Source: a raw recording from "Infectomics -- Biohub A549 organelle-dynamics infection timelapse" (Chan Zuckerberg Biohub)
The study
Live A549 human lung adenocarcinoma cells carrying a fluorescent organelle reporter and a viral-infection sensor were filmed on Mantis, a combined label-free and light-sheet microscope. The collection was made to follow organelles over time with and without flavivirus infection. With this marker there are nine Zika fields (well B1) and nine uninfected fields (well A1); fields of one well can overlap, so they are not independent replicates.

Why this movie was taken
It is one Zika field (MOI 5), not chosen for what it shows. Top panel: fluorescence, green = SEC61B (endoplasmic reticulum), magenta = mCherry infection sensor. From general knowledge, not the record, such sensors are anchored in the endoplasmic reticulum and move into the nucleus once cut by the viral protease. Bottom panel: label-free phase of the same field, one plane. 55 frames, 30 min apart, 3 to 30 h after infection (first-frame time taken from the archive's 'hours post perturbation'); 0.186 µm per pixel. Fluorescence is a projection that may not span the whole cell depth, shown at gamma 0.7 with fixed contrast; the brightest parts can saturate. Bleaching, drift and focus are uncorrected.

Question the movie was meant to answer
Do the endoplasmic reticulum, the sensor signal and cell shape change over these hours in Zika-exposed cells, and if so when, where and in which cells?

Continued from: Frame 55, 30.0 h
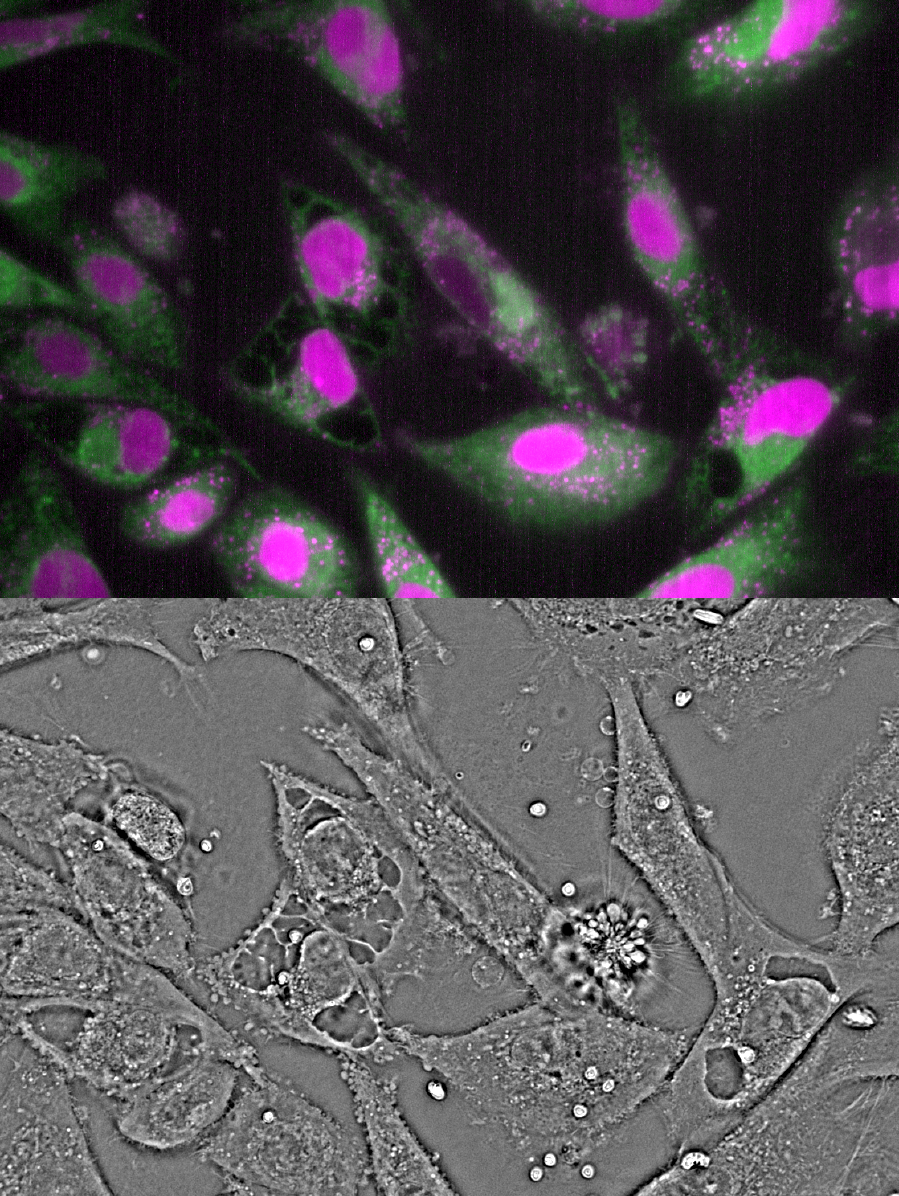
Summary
Zika translates its polyprotein at the endoplasmic reticulum (ER), where its protease should cut the sensor and free mCherry to enter the nucleus. At 3 h these cells had a fine SEC61B mesh and mostly sensor-dark nuclei. Three cells entered mitosis by 5.0–7.5 h and another at the left edge by 9.5 h. The central division gave two normal-looking sisters; the upper-left one gave daughters with fragmented, sensor-poor nuclei; the third pair apparently re-merged by 15 h, then died at 16–16.5 h.

Selective nuclear sensor rose from about 8–9 h in one cell, by 10.5 h in several, and was widespread by 24 h. Two sensor-positive cells divided, by 19 and 21 h; daughters probably re-imported mCherry already released.

A dense SEC61B mass formed beside one sensor-rich nucleus over 12.5–15 h and beside others from 15.5 h. Large vacuoles opened at about 22, 24 and 25.5–26 h in three sensor-rich cells, with smaller ones in a fourth by 25 h. Two sensor-positive cells died, at 25.5 h and 28–28.5 h, neither with large vacuoles first. Nuclear entry came well before gross structural change in the cells followed from the start, with very different outcomes between neighbours.

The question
Partly answered. Sensor changes first: compare mostly dark nuclei at 3.0 h with selective filling at 10.5–12.0 h and strong filling at 24.0–30.0 h. ER and shape change later, in a minority: juxtanuclear masses (12.5 h onward, clearest at 24.0 h), then vacuoles bordered by SEC61B (22.0–30.0 h), mainly in the two central sisters and the right-hand cell. The brightest SEC61B cell fills its nucleus yet remains spread, without large vacuole chambers, at 30.0 h.

Early rounding was mostly mitosis. In two uninfected fields, clearly resolved nuclei mostly stayed near the early level seen here to 30 h, and no comparable vacuole chambers or apoptotic deaths were seen, which favours a viral cause. Lobed nuclei and looser juxtanuclear ER occur there too, and a low-sensor cell here also formed an ER patch, so neither is specific. Another Zika field of the same well also had sensor-filled nuclei beside compact ER bodies, and deaths. These are few fields from one well per condition; focus shifts and saturation limit timing, and per-cell attribution needs viral staining.

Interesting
1. The two central vacuolating cells are the sisters born at 5.5 h, followed side by side in nearly every frame. Their nuclear sensor rose almost in parallel and they vacuolated about 3–4 h apart. Inherited virus dose or cell state, or local spread, could explain this. Confidence is fairly high in the lineage, low in the cause. Complete lineage tracking could test whether sisters match more closely than unrelated neighbours.

2. ER masses preceded vacuolation in the right-hand cell and the lower-left spindle-shaped cell, but the touching pair's left partner lost its patch at 21 h and died at 25.5 h without large vacuoles. One vacuole later shrank, so swelling can reverse. Masses might be the juxtanuclear ER compartment Zika builds in other cells (PMC13517270) or crowded ER. Staining for dsRNA and NS3, with ER-lumen, endosome and macropinosome markers or electron microscopy, could identify both structures.

3. Two of the three early divisions left fragmented nuclei, and all their resolved daughters stayed low in nuclear sensor. One pair merged and died; a daughter of the other rounded, recovered and survived. Its parent was already lobed at 3 h, so ordinary A549 error is the simpler reading, though infection could disturb mitosis. Confidence in the merger is moderate, in a viral link low. DNA and membrane labels in infected and uninfected cells would test it.

